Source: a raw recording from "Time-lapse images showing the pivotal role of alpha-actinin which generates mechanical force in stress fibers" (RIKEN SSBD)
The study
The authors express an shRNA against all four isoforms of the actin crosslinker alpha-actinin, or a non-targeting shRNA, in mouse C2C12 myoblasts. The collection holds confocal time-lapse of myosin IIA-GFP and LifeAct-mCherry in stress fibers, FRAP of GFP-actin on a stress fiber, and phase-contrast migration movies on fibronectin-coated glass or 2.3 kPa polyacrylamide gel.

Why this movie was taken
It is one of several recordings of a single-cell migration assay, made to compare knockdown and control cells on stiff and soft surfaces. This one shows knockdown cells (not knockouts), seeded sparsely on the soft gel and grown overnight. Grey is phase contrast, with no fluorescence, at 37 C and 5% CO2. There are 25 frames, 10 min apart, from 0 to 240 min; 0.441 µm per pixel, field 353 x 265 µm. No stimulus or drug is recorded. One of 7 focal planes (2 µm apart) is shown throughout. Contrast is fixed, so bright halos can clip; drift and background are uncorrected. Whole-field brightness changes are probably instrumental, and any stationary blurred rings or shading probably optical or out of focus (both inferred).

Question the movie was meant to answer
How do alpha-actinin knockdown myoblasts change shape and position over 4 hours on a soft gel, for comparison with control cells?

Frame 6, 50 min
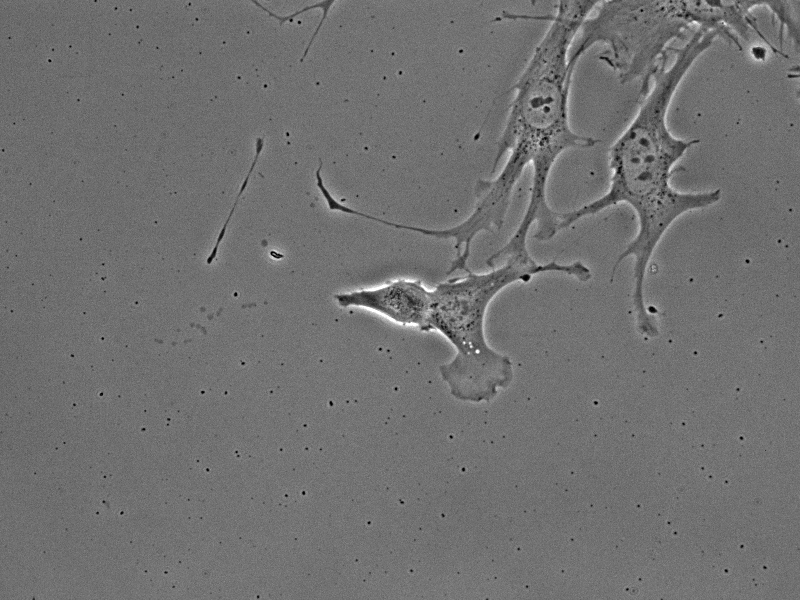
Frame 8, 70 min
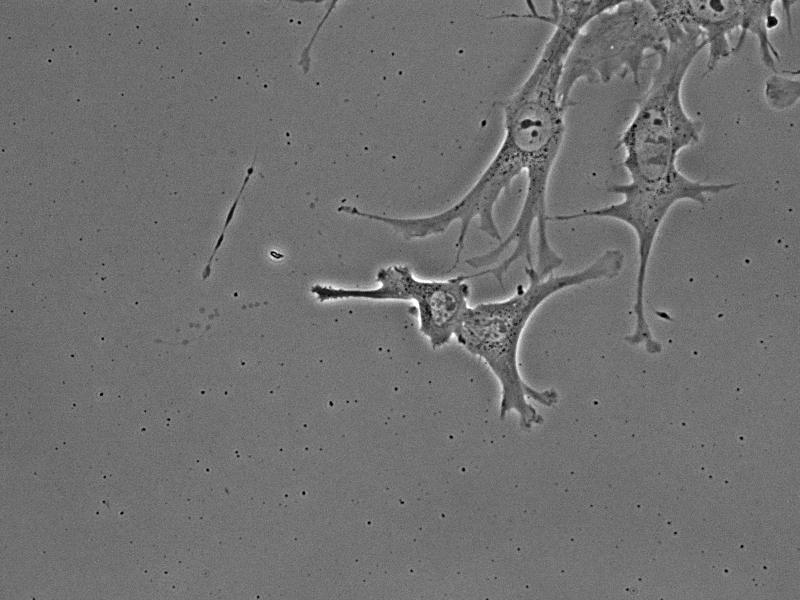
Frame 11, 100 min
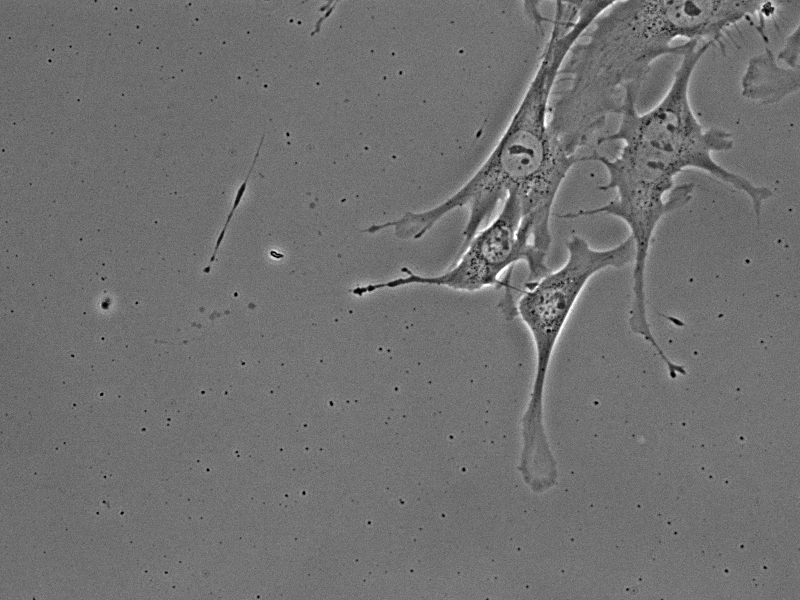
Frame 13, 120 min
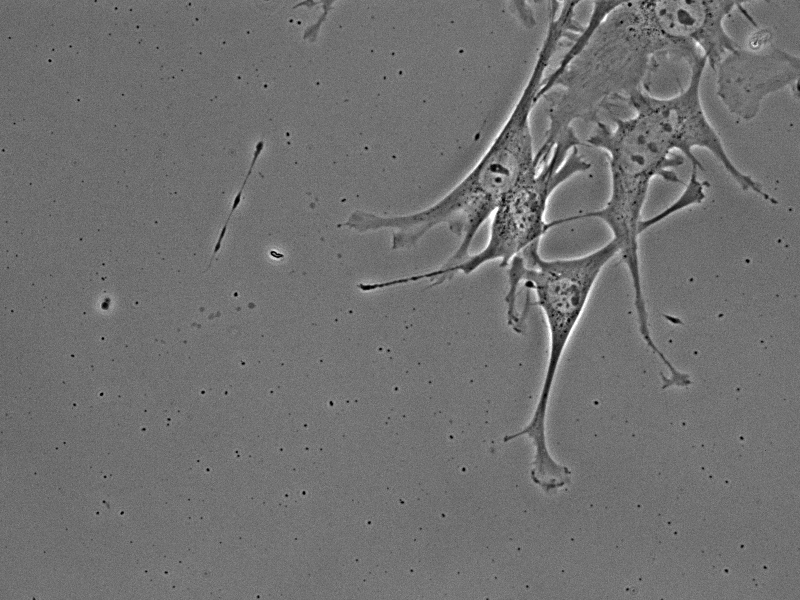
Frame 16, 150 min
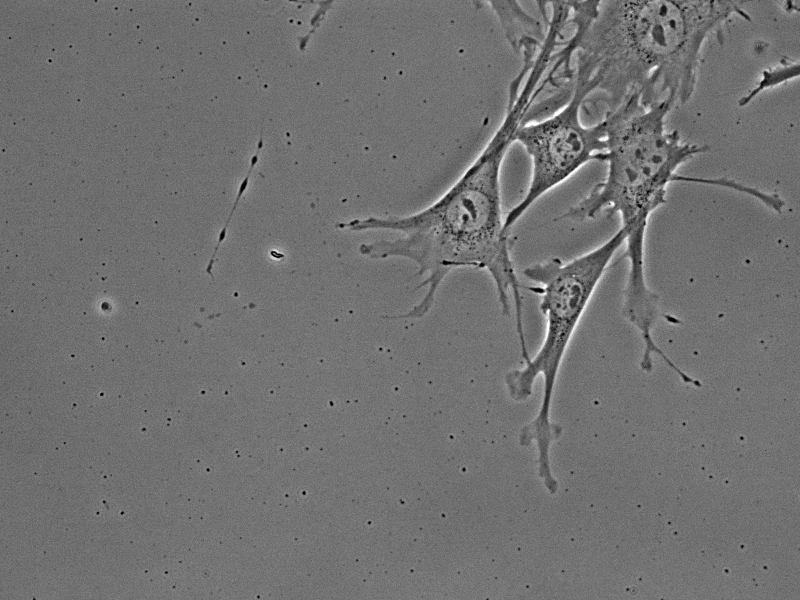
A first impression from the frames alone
The first neighbour's nucleus appears to rotate steadily one way, by well over 90 degrees. Seen: this nucleus carries one rod-shaped and one small round nucleolus, which act as natural marks. The small one lies below or below-right of the rod at about 50-100 min, below-left at 130-160 min, left at 180-210 min and upper-left at 230-240 min. The rod goes from near horizontal at 80 min through near vertical at 160-180 min and back toward horizontal by 240 min. By eye this is roughly 150 degrees in one sense, continuing after the cell's travel has mostly stopped at 150 min. Known: motor proteins on microtubules and flow of perinuclear actin can turn nuclei, while actin cables over the nucleus restrain them. Inference: weaker stress-fiber crosslinking could loosen this restraint. The notes measured only nuclear position, so this is an unused readout.

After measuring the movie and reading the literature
Myoblast nucleus turns half a revolution; control too
The nucleus of one crawling mouse muscle-precursor cell turned about half a revolution clockwise in four hours, but the one control nucleus that could be followed turned at least as far, so these movies give no reason to blame the loss of alpha-actinin.

No comparison between knockdown and control rates was possible: only one control nucleus could be tracked, and the dataset has no rescue or motor perturbation. What follows is therefore a confirmed observation, a counter-example to its proposed cause, and no tested mechanism.

The first reader saw a real thing. The flat neighbour's nucleus carries a rod-shaped and a round nucleolus, visible in all 25 frames. The rod's axis, and the line from rod to round nucleolus, each turn 193 degrees clockwise on screen in 240 minutes, with single-frame disagreements up to about 27 degrees. Tracking the whole nuclear pattern gives 164 degrees. De-rotated pictures roughly superpose, so the nucleus turned in the plane; its nucleoli did not merely change places. It is one-way but not steady: about a third occurs between 120 and 160 minutes. One focal plane is shown without projection or averaging, so processing is unlikely to have produced it.

The suggested cause is not supported. An isolated control cell with non-targeting shRNA on the same gel turns its nucleus a net 226-230 degrees in the same sense, most of it after 50 minutes. That is 1 of 1 trackable control nuclei; the second control movie could not be tracked. Some measurements of this control gave less, 120 and 194 degrees, from runs that visibly failed or drifted. Among 8 knockdown nuclei, 4 turned clockwise by more than 70 degrees and 4 turned little or the other way. One knockdown nucleus was the fastest of all, 136 degrees in 80 minutes. Large rotation thus does not require alpha-actinin loss; whether loss changes its rate is untested.

What turns the nucleus is not shown. The cell swings its front from downward to leftward and may carry the nucleus part of the way. Granules appear to stay below the nucleus, but measuring them was inconclusive. A daughter cell squeezes past during the fastest bout, yet moves the wrong way to drag the nucleus clockwise. Motors or actin flow remain inference from established knowledge.

The record does not mention nuclear rotation; the source paper was not found. The nearest paper opened, on C2C12 chirality, lists nuclear rotation among known handed behaviours (PMC10942803). A 2010 paper with nuclear rotation in its title is cited for C2C12 myoblasts but was not opened. What remains new is a set of angles for a few nuclei on soft gel.

Conclusion: observation confirmed; interpretation not supported; ordinary behaviour, low interest.

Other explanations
(1) Alpha-actinin loss causes or clearly increases rotation: about 8%. For: 4 of 8 tracked knockdown nuclei turned more than 70 deg clockwise, one faster than the control. Against: the 1 trackable control nucleus turned further over its whole movie than any of them; 4 of 8 knockdown nuclei turned little or counter-clockwise. A modest effect on rate is untested, not excluded. (2) Whole-cell turning carries the nucleus: contributes an unmeasured share. For: the front shifts from pointing down to pointing left, also clockwise. Against: by eye granules lie mainly below the nucleus early and late, but the granule measurement did not settle it: direction was -104 deg at f1-2, about 67-111 at f3-10, then scattered between -7 and 91, with R only 0.05-0.26. By eye the control's long process kept its direction while its nucleus turned. (3) A passing daughter cell drags the nucleus around f12-f16: about 5%. For: the fastest bout overlaps the contact. Against: it moved upward on the nucleus's right side, the wrong way for clockwise drag; rotation began before and continued after; the control cell has no neighbour in view. (4) Nucleoli rearranging, tumbling out of plane, or display artefact: below 5%. Against: two nucleolar angles with the same total, superposing de-rotated images. Only one focal plane was available, so a small out-of-plane tilt is not excluded. (5) Handedness of C2C12 cells: open, see novel case.

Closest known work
Nearest opened: PMC10942803 (passages), C2C12 chirality and organelle positioning; its introduction lists rotational movement of the nucleus among known handed behaviours, citing Yamanaka and Kondo 2015 on pigment cells. Same: cell line, nuclear rotation as known behaviour. Differs: micropatterns, organelle placement; no nuclear-angle tracking in the passages read. Left as new: only the numbers for a few C2C12 nuclei on a 2.3 kPa gel. Not opened: Brosig et al. 2010, 'Interfering with the connection between the nucleus and the cytoskeleton affects nuclear rotation, mechanotransduction and myogenesis', seen as ref 56 in PMC6406650 (opened at passages), which cites it for C2C12 myoblasts and LINC disruption; that its rotation data are in C2C12 is inferred. PMC9922260 (passages): alpha-actinin-1 overexpression reverses actin tilt on patterns; no nuclear rotation in the passages read. PMC10227020, PMC7820809 and PMC10192571: no match. From memory only (leads): Levy and Holzbaur 2008 on dynein; Kumar et al. 2014 on actomyosin; not returned by searches 29 and 30.

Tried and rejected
A first tracker with a small window jumped off the nucleus at f16; repeated wider. Tracks that drifted off were discarded after viewing strips: the main movie's lower and small daughters, control 0207_8, 0204_4 upper-right cell in its first run and lower cell after f9. The second neighbour's +154 deg has correlations down to 0.46. Control 0207_9: nucleolus matching failed at about f5-f12 (whole-movie total +120) but agreed with the tracker over f14-f25 (about +156 against +148); retracking f6-f25 with four settings gave +268, +264, +240 and, in a run whose window drifted, +194; backward run 262. Granule direction gave no reliable angle. No genotype test attempted: one control nucleus. No further measurement was run at the final check because the call budget was nearly used up. Raw-data handling: one focal plane of seven is shown, with no projection or averaging, and the chosen plane is constant in the main and 0207_9 movies (metadata), so these could not create the rotation; 10-min sampling could alias only if turns exceeded 90-180 deg per frame, and steps are mostly below 40 deg (one control step is about 46 deg).

